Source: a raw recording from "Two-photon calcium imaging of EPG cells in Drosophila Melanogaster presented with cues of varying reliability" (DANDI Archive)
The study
The authors image EPG head-direction (compass) neurons in head-fixed Drosophila walking on an air-supported ball, with a bright stripe and/or wind as direction cues, and ask how cue reliability shapes the head-direction signal and how cues are combined and learned.

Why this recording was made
It is one of many. Here an adult female (fly 36, 60D05/GCaMP7f) has only the stripe, in closed loop (it moves with the fly's own turns), before a block pairing stripe and wind. GCaMP7f brightens with calcium, a proxy for activity. The protocerebral bridge, a row of glomeruli in which each half maps the full circle of directions, runs across the frame. Top: fluorescence, mean of 12 planes, so depth is lost. Bottom: rise above each pixel's 20th percentile in this clip, more smoothed; steady signal is removed and leftover brain movement can appear. 183 frames, about 0.33 s apart (3 volumes averaged), 0 to 59.49 s; no scale. Rigid in-plane motion correction; no bleaching correction stated; view rotated, possibly mirrored. The clip was the stretch with most turning among three random ones. Ball heading, sampled every 1.5 s: almost constant from about 1.5 to 18 s, then turns in both directions, ending near -126 degrees.

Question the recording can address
Where in the bridge is EPG activity, and does it change over time or with the fly's turning?

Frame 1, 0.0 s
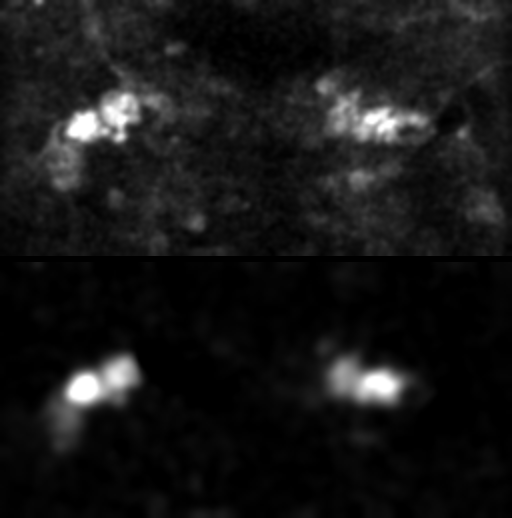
The EPG neurons are holding a head-direction estimate as two separate patches of activity, one in each half of the bridge. Each EPG has dendrites in one wedge of the ellipsoid body and sends an axon to one bridge glomerulus. From other work, recurrent excitation and broad inhibition, including from Delta7 neurons in the bridge, confine activity to a single bump in the ellipsoid body. Because each half of the bridge repeats the circle, that bump should appear here twice. PEN neurons push it around as the fly turns, while ring neurons carrying visual cues such as the stripe anchor it through plastic inhibitory synapses. The recording tests whether this activity moves with the fly's turns.

At this moment GCaMP7f signal is concentrated in a few neighbouring glomeruli per half: in each, one strongly active glomerulus has a weaker neighbour toward the midline, and in one half a faint lateral neighbour too. The glomeruli near the midline are quiet, as expected if activity elsewhere on the ring is suppressed. These patches also stand well above their own 20th percentile, so the same glomeruli must be dimmer at other times in the clip, through bump movement or a change in bump strength. One frame cannot say which heading this represents.

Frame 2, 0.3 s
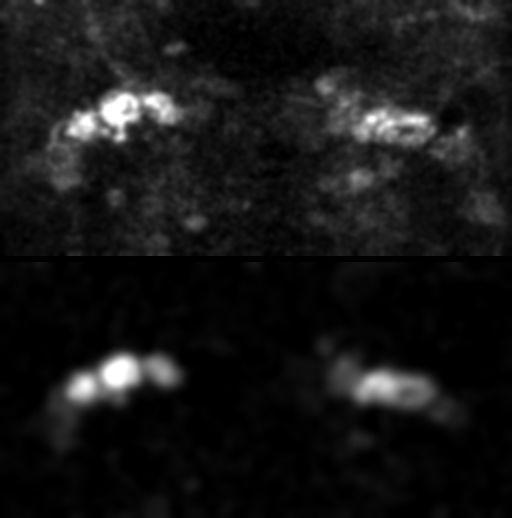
The compass estimate is rotating. In one half of the bridge, peak activity passes from the lateral glomerulus to its neighbour nearer the midline, and the next glomerulus inward, nearly silent before, switches on. In the other half, activity spreads away from the midline: the medial neighbour fades while a glomerulus lateral to the old peak brightens. Both patches thus travel the same way along the bridge, as expected if each half repeats the circle in the same order. The glomeruli stay put while their brightness changes, so brain movement is a poor explanation, and bump movement now accounts for at least part of the earlier contrast with baseline.

The shift is roughly one glomerulus, about 45 degrees if eight cover the circle. Probably the fly is turning and PEN neurons on one side are pushing the bump, helped by the moving stripe; heading sampled every 1.5 s cannot confirm this. Lingering calcium and GCaMP7f decay may keep the trailing glomeruli bright.

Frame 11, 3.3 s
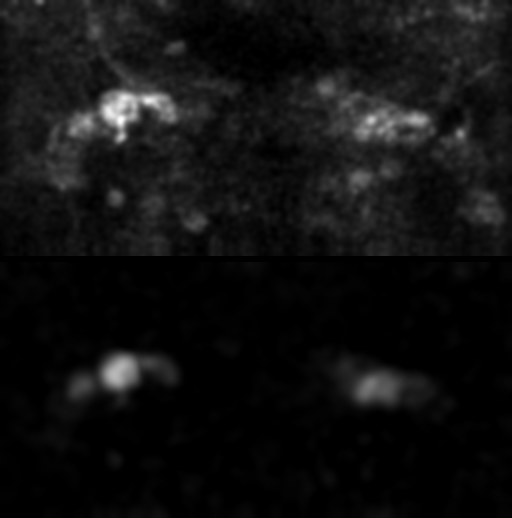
The head-direction bump has stopped travelling and is weakening in place. Its rotation finishes by about 0.7 s: the lateral glomerulus fades further while its neighbour toward the midline strengthens. After that, the same central glomerulus leads its half through 3.3 s, which fits ball heading staying within a degree from 1.5 s. The opening rotation totals roughly 50 degrees, yet the ball turned only 11 degrees between 0 and 1.5 s, so the bump was probably still catching up with a turn made before the clip. Meanwhile GCaMP7f signal above baseline falls by more than half in both halves, while the background around the bridge stays level, so bleaching or loss of focus is an unlikely main cause.

The decline takes about 2 s to run most of its course. That is slower than GCaMP7f decay alone, which halves in roughly 0.3 s in fly visual neurons [PMC10060165], so EPG activity itself has probably dropped. In other recordings the bump is stronger at higher turning speed, and blocking PEN output weakens it [PMC5440168]; less PEN drive in a fly that is no longer turning could explain this, though walking speed is not given. At 3.3 s the flanks hint at a slight shift back, but flanking activity has fluctuated similarly throughout.

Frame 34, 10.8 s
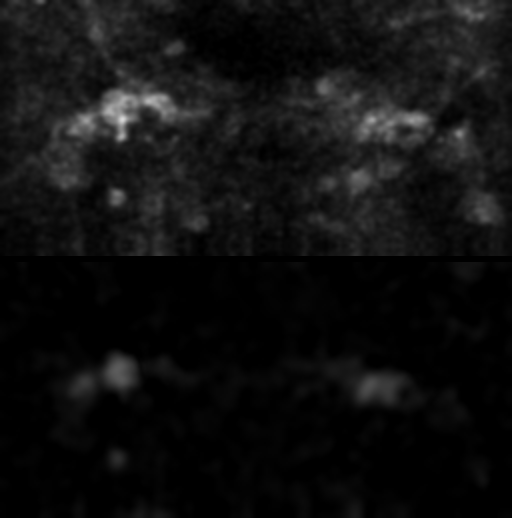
The EPG network keeps nearly the same heading while the bump leans slightly backward and stays weak. The same central glomerulus leads its half throughout, while its neighbour toward the midline falls close to baseline by about 5.9 s and the lateral neighbour gains modestly until 8.2 s. In the other half, the lateral flank fades as the flank nearer the midline strengthens. These matched changes run opposite to the opening rotation and support the earlier hint of a shift back, by less than one glomerulus.

Sampled ball heading stays within a degree throughout, so drift of the internal estimate is likelier than a turn; the stripe should limit larger drift. Most of the weakening was over soon after 3.3 s: both patches then hold, rise slightly around 8.2 s, and dim again. At 10.5 s the bump leans briefly forward, by under half a glomerulus and more clearly in one half. Bump position thus persists to within about half a glomerulus while its amplitude is low, probably through recurrent excitation with weaker movement-related drive. A soma-like spot outside the bridge brightens gradually as the bump weakens, so it could be an EPG cell body; faint signal near the midline at 10.8 s leaves small brain movement possible.

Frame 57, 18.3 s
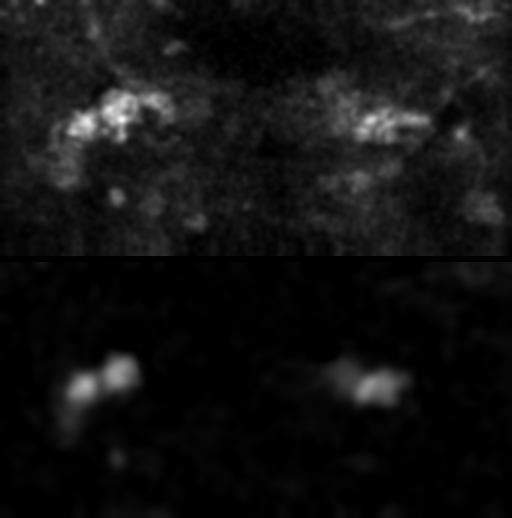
The EPG bump rocks slightly around a held heading, recovers strength gradually, and then leans further in the backward direction. It returns from the brief forward lean by about 12 s, with the lateral neighbour gaining on the central glomerulus in one half while the flank nearer the midline strengthens in the other, and stays there until about 14.4 s. Both lean forward by 15.7 to 17.0 s. Because the halves shift together along the bridge, this looks like real sub-glomerular movement of one estimate. Sampled ball heading stays within about 2 degrees throughout, so network drift limited by the stripe is likelier than turning.

The bump is weakest at about 12 to 13 s and has partly recovered by 14 s, before any turn appears in the sampled heading, so turning cannot be the only thing that sets its strength; forward walking or arousal could contribute. Between 17.3 and 18.3 s, the lateral neighbour rises to nearly match the central glomerulus, the next one outward brightens faintly, and the opposite patch strengthens toward the midline. Heading at 18.0 s has still barely changed, so if renewed PEN drive is strengthening and pushing the bump, it starts just before a large turn. The soma-like spot does not brighten with it, and the faint midline signal of 10.8 s has gone, so brain movement is an unlikely cause.

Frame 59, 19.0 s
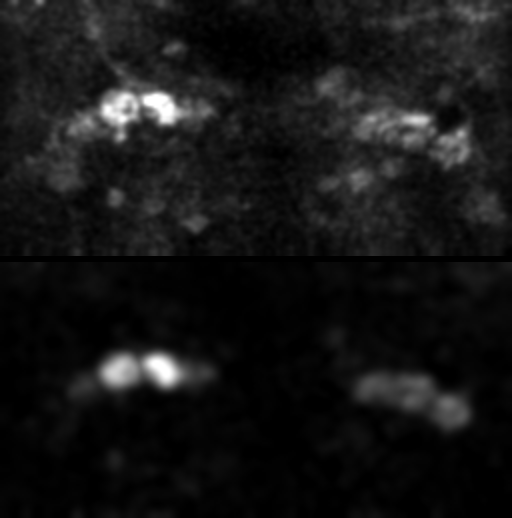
The compass estimate reverses and rotates quickly, in the same direction as the opening rotation. In one half of the bridge, the peak passes from the lateral pair to the central glomerulus by 18.6 s and to its neighbour nearer the midline by 19.0 s, while the lateral glomerulus nearly falls silent. In the other half, the flank nearest the midline fades and a glomerulus farther lateral switches on. The backward lean at 18.3 s was therefore brief.

The bump moves by roughly one glomerulus or slightly more in 0.7 s, perhaps 45 to 60 degrees. That fits a real turn as ball heading starts to change, probably with PEN neurons on one side pushing and the moving stripe helping. The leading glomeruli strengthen in one half, while the other patch becomes broader and dimmer, possibly because averaging blurs a moving bump or glomeruli differ in GCaMP7f signal. The trailing glomeruli's rapid dimming supports the view that the earlier slow decline reflected EPG activity, not sensor decay.

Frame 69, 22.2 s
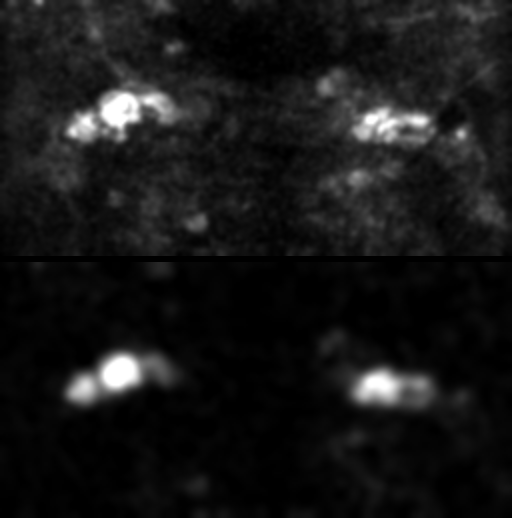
The compass estimate overshoots a little further, then turns around and retraces its path. Until 20.6 s the bump continues the 19.0 s rotation more slowly: in one half of the bridge the central glomerulus falls almost silent as the two nearer the midline take over, while in the other half activity reaches the most lateral glomeruli seen so far. By 21.2 s both halves are back to nearly their 19.0 s pattern, and by 22.2 s the central glomerulus leads again with its lateral neighbour, while the opposite patch has moved toward the midline.

The return covers roughly 1.5 glomeruli (perhaps 60 to 70 degrees) in 1.6 s, which fits a turn reversal; probably the opposite side's PEN neurons now dominate, with the stripe helping. Because the same glomeruli pair up across halves in both directions, one estimate on a fixed map explains this well. Both patches also end stronger, perhaps from movement-related drive, though unequal signal among glomeruli could contribute.

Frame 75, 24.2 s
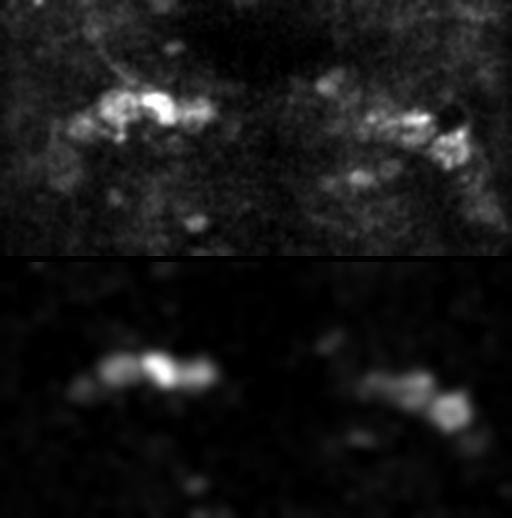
The compass estimate pauses, then rotates again in the direction of the 19.0 s turn. Until about 23.2 s the bump creeps slightly further backward: in one half of the bridge the lateral neighbour gains on the central glomerulus while the flank nearer the midline fades. From 23.5 s this reverses, and by 24.2 s the peak has passed to that medial flank and the next glomerulus inward has switched on. In the other half, activity leaves the medial side for a far lateral glomerulus, almost silent at 23.2 s.

The bump moves by roughly 1 to 1.5 glomeruli in about a second, most of it after 23.5 s. This fits another turn reversal, probably with the balance of PEN drive switching again.

Both patches stay bright while nearly stationary, then broaden and dim as they move, so movement-related drive alone does not explain the stronger signal at 22.2 s. Unequal GCaMP7f signal among glomeruli, or averaging over a moving bump, probably contributes.

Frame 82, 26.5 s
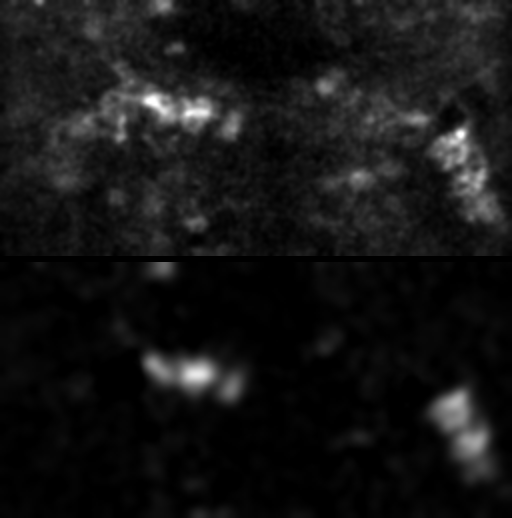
The compass estimate keeps rotating in the same direction, but more slowly and unevenly, and reaches its farthest position in the clip so far. By 24.5 s the trailing central glomerulus has mostly switched off, and the bump barely moves until about 25.5 s. The peak then passes inward in that half, and by 26.5 s a still more medial glomerulus, silent at 24.2 s, is active. In the other half, the medial glomeruli fall nearly silent as activity spreads to the far lateral end.

The shift is roughly 1 to 1.5 glomeruli (perhaps 45 to 65 degrees) over 2.3 s, which fits a continued turn with weaker or intermittent PEN drive. Both patches narrowed as the rotation slowed, supporting motion blur plus decaying calcium as a cause of the breadth at 24.2 s.

A small spot outside the bridge, at the edge of the view, brightens as the bump advances. It could be an EPG cell body tuned to these headings, though small brain movement could also explain it.

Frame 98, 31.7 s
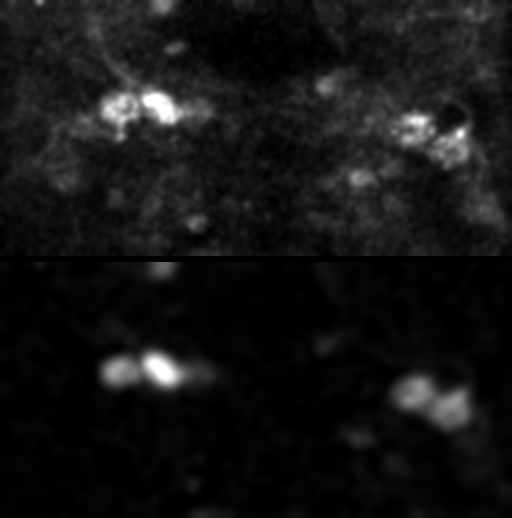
The compass estimate reaches a new extreme, wavers there, then turns around and rotates back. By 27.5 s activity in one half of the bridge is led by the most medial glomerulus yet used, while in the other half it peaks at the far lateral end. Both halves slip back by about half a glomerulus until 28.4 s and forward again by 29.4 s, probably small turns around a briefly held heading.

The return then runs steadily: activity leaves the medial and far lateral extremes together, and by 31.7 s the central glomerulus and its opposite partner are active again. This covers roughly 1.5 glomeruli (about 65 degrees) in about 2.3 s, slower than the 22.2 s reversal. Sampled ball heading turns back by about 50 degrees over nearly the same period, from -75 at 27 s to -25 at 31.5 s, so this is a gentler real turn, probably with the balance of PEN drive switched.

One patch brightens as it returns while the other does not, so unequal glomerular signal explains this better than a stronger bump. The edge spot dips with the slip back, brightens to about 30 s and then dims as the bump returns, so it could be a broadly tuned EPG cell body with slow calcium.

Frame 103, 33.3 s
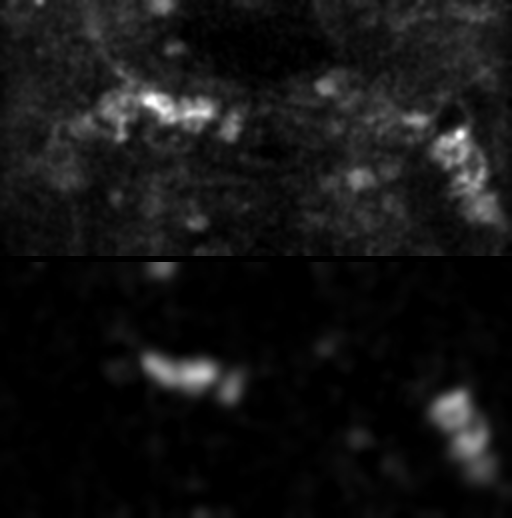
The compass estimate finishes its backward return, then reverses sharply and rotates the other way. Until 32.4 s the bump still creeps backward: in one half of the bridge the central glomerulus catches up with its medial neighbour, while the opposite patch gains toward the midline and fades laterally. At 32.7 s the next two glomeruli inward switch on, and the opposite half lights up toward its far lateral end. By 33.0 s the central glomerulus is nearly silent, and movement slows by 33.3 s.

The bump covers roughly 1.2 to 1.4 glomeruli (about 55 to 60 degrees) in just under a second, faster than the preceding return. Sampled ball heading also reverses, by 26 degrees between 31.5 and 33.0 s, so this is a brisk turn in the new direction, probably with the balance of PEN drive switched again. The bump appears to move further than the ball, though samples 1.5 s apart can miss the ends of a turn.

At 32.7 s old and new glomeruli glow together, as averaging and lingering calcium would produce. The edge spot dims slightly as the bump finishes its return and recovers as it swings forward, which keeps the heading-tuned cell-body reading open.

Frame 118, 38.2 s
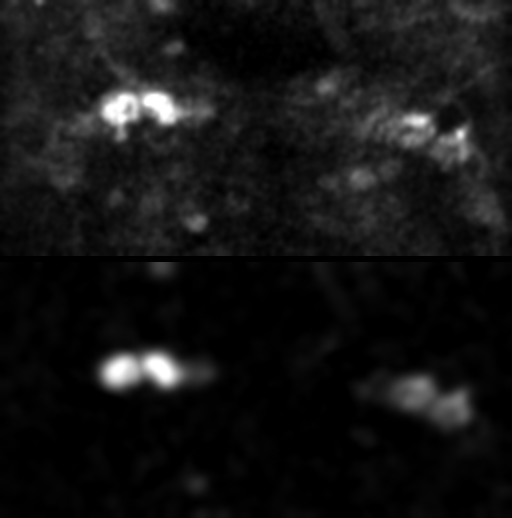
The compass estimate wavers near its new heading, then rotates backward in two steps. Around 34.3 s the bump slips back by about half a glomerulus: in one half of the bridge the most medial glomerulus fades as the central glomerulus's medial neighbour takes the lead. By 36.0 s both halves have returned to nearly their 33.3 s pattern. Activity then leaves the medial and far lateral extremes together by 36.9 s, pauses with a slight forward slip until about 37.9 s, and moves on; by 38.2 s the central glomerulus matches its medial neighbour while the opposite patch has moved toward the midline.

The net return is roughly 1.2 glomeruli (about 55 degrees) in 2.2 s. Sampled ball heading rocks the same way, from -51 at 33.0 s to -32, -50 and then -35 degrees at 37.5 s, so these are real turn reversals, probably with the opposite PEN drive dominating and the stripe helping. One patch again strengthens strongly while the other does not, supporting unequal glomerular signal over a uniformly stronger bump.

From 34.3 to about 35.3 s the lateral patch dims abruptly, as do three spots outside the bridge, two of them near it and one at the edge of the view. That points to brief brain movement out of the imaged planes, so the size of the first slip is uncertain.

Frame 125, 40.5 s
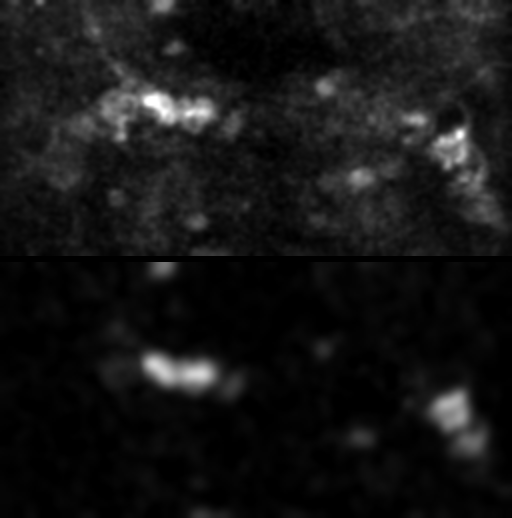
The compass estimate stops its backward return and rotates the other way again. The bump edges slightly farther back until 38.6 s, then turns around by 38.9 s. Most of the movement follows by 39.9 s: in one half of the bridge the central glomerulus dims sharply as the glomerulus two places inward switches on, while activity in the other half leaves the medial side for the lateral glomeruli. Movement then slows, and by 40.5 s a still more medial glomerulus and its far lateral counterpart are becoming active.

The shift is roughly one glomerulus (about 45 to 50 degrees) in just under 2 s. Sampled ball heading turns 19 degrees the same way between 39.0 and 40.5 s, which supports another turn reversal, probably with PEN drive switching sides. One patch weakens while the other strengthens, again favouring unequal glomerular signal over a change in overall bump strength.

The edge spot and two soma-like spots brighten modestly while another fades. They could be EPG cell bodies tuned to different headings, but small brain movement remains possible.

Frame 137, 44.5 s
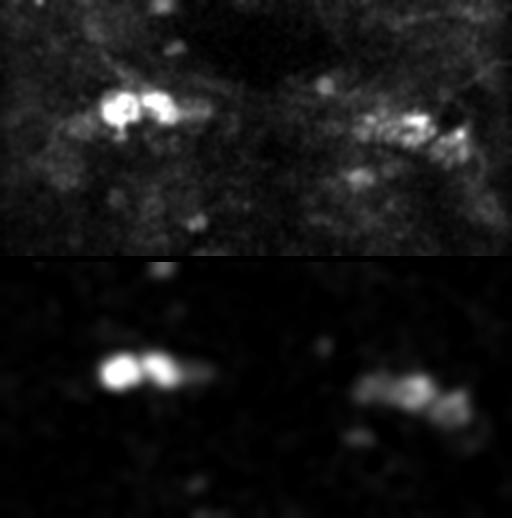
The compass estimate completes its forward swing, then rotates back in two bouts. By 41.2 s the most medial glomerulus of one half switches on as the central glomerulus's medial neighbour dims, and the far lateral end of the other half strengthens. The return starts by 41.8 s, and by 42.5 s the central glomerulus is active again. The bump slips forward slightly through 43.8 s, then moves back by 44.5 s, when the central glomerulus brightens strongly and the opposite patch spreads toward the midline.

The net return is roughly 1.4 glomeruli (about 60 to 65 degrees) in 3.3 s. Sampled ball heading does the same: it turns back 20 degrees by 42.0 s, slips forward 9 by 43.5 s, and is the same reversal in outline. This was therefore a turn interrupted by a small counter-turn, probably with PEN drive favouring the opposite side, easing, then favouring it again.

One patch becomes much brighter while the other mainly broadens, consistent with unequal glomerular signal, although turning may also strengthen the bump. The edge spot fades modestly after 41.2 s, as expected of a heading-tuned cell body, though weakly.

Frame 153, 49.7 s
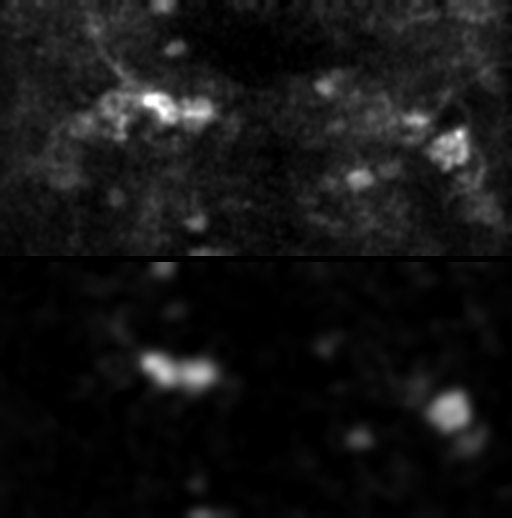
The compass estimate goes more than half a glomerulus farther backward, then reverses into one long, slow forward rotation. By 45.4 s the lateral glomerulus of the bright pair dominates its half, with its medial partner dimmed and the next glomerulus outward faintly on, while the opposite patch shifts toward the midline. From 46.1 s the medial partner regains signal and takes the lead by 48.0 s. By 49.7 s the lateral one is almost silent, the next glomerulus inward is active, and the other half has concentrated in a far lateral glomerulus.

The rotation covers roughly 1.4 to 1.6 glomeruli (about 60 to 70 degrees) in 4.3 s, with the largest step after 48.7 s. Sampled ball heading also moves steadily, from +2 at 45.0 s to -37 degrees at 49.5 s, so this is a gentle turn, probably with a smaller imbalance in PEN drive than in the brisk forward swings. Neighbouring glomeruli trade activity gradually, so the bump appears to slide rather than jump.

One patch dims much more than the other, again supporting unequal glomerular signal. The edge spot stays dimmer while the bump is backward and brightens again as it moves forward, consistent with a broadly heading-tuned EPG cell body.

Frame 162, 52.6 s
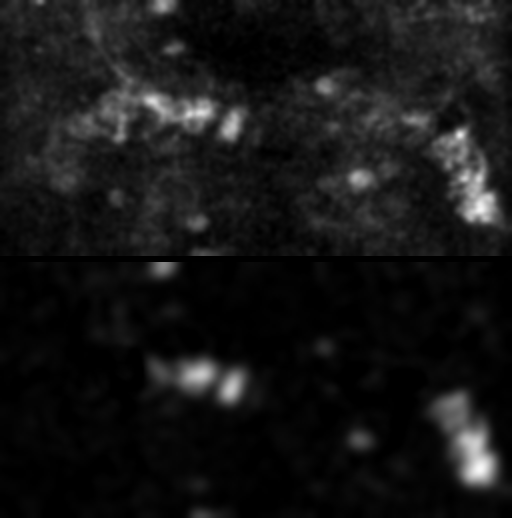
The compass estimate edges forward, slips back, then swings quickly forward again. Until 51.0 s the flank nearer the midline in one half and the far lateral flank in the other gain slightly together. At 51.6 s both flanks dim, while glomeruli on the trailing side of each half become faintly active, most clearly at 52.0 s. This matched change suggests a brief counter-turn, though network drift is possible.

By 52.3 s activity extends inward in one half and reaches the far lateral end of the other. At 52.6 s those leading glomeruli are strongest and the previous leaders are fading. From 52.0 s the bump moves roughly 1.2 glomeruli (about 55 degrees) in under a second. Sampled ball heading turns 24 degrees the same way between 51.0 and 52.5 s, so this is a brisk turn, probably with renewed one-sided PEN drive.

Each patch spans three glomeruli, probably because lingering calcium and averaging add a trailing edge. Soma-like spots within the view change little, so brain movement is an unlikely cause, while the edge spot dips with the slip back and brightens with the swing, as a heading-tuned cell body would.

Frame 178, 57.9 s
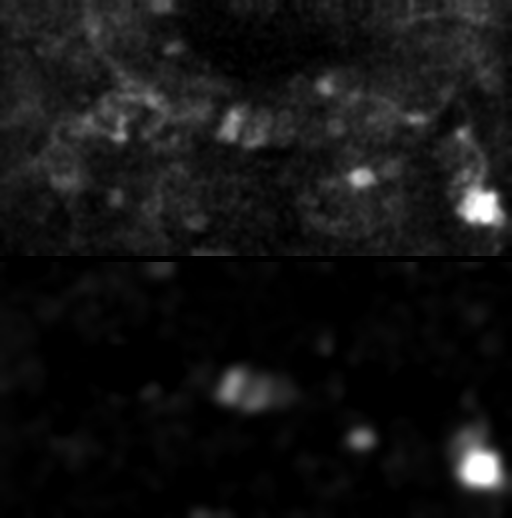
The compass estimate settles, holds, then rotates forward in a second step to its farthest position in the clip. By 53.6 s the trailing glomeruli of both halves have faded, and the bump then barely moves until 55.2 s. By 56.2 s the glomerulus two places inward from the central one has nearly switched off, the one nearer the midline leads, a still more medial glomerulus has come on, and the opposite patch has condensed into the far lateral end. Movement then slows, with the innermost signal strengthening modestly through 57.9 s.

The total is roughly one glomerulus (about 40 to 50 degrees). Sampled ball heading holds near -65 degrees until 54 s and then turns to -116 by 57 s, so this is a paused turn, probably with one-sided PEN drive easing and then returning.

With one patch at its lateral end, further rotation should bring activity into the medial end of that same half. The faint new signal at the midline could be the start of this wrap-around, but its side is unclear.

The lateral patch brightens strongly as the other dims, again favouring unequal glomerular signal. A soma-like spot brightens at the same step, possibly a heading-tuned EPG cell body.

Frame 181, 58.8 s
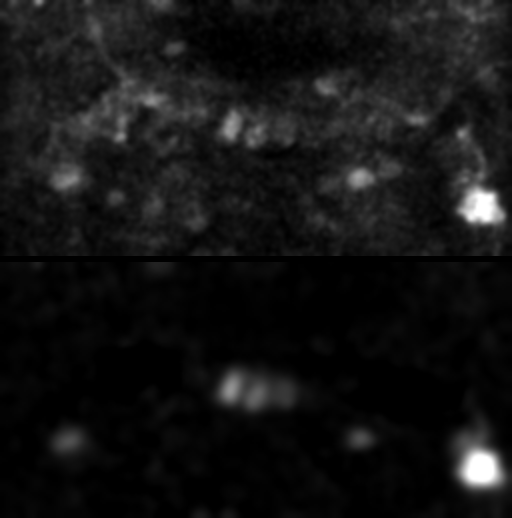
The compass estimate wavers, then rotates farther forward, and activity begins to wrap around the map. Until 58.5 s the bump leans slightly back: of the glomeruli near the midline the most lateral strengthens, its neighbours toward the midline dim, and faint signal appears one place farther out. At 58.8 s this reverses. The signal at the midline becomes a distinct third glomerulus, and the medial flank of the opposite lateral patch fades.

At the same step, the far lateral end of the half whose patch is near the midline switches on from almost nothing. Because each half repeats the circle, a bump leaving one end should re-enter at the other, so this supports the wrap-around suggested at 57.9 s, although an EPG cell body there is possible.

The forward step is probably about half a glomerulus in 0.3 s, fitting renewed one-sided PEN drive. Soma-like spots do not brighten with it, so brain movement is unlikely.

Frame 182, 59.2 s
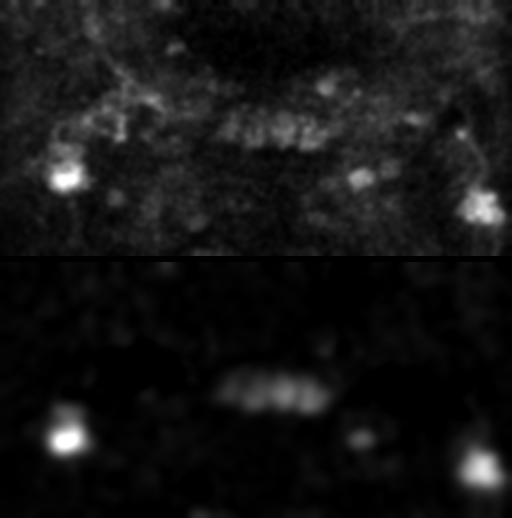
The compass estimate swings rapidly forward and wraps around the map in both halves of the bridge. In the half that had been active near the midline, the two medial glomeruli dim as the far lateral end brightens strongly and the next glomerulus inward comes on faintly. In the other half, the far lateral glomerulus dims but stays bright, while the third glomerulus at the midline strengthens and a fourth, silent at 58.8 s, switches on. That third glomerulus therefore probably belongs to this half, so the row of four is two patches meeting at the midline, one leaving and one arriving.

These paired exchanges strongly support one bump on a circle represented twice, and make a cell body a poor explanation for the lateral signal. The bump moves by roughly one glomerulus or slightly more (perhaps 45 to 60 degrees) in 0.3 s, fitting a fast turn with strong one-sided PEN drive. Lingering calcium and averaging probably keep the trailing glomeruli visible. The neighbouring soma-like spot stays steady, arguing against brain movement.

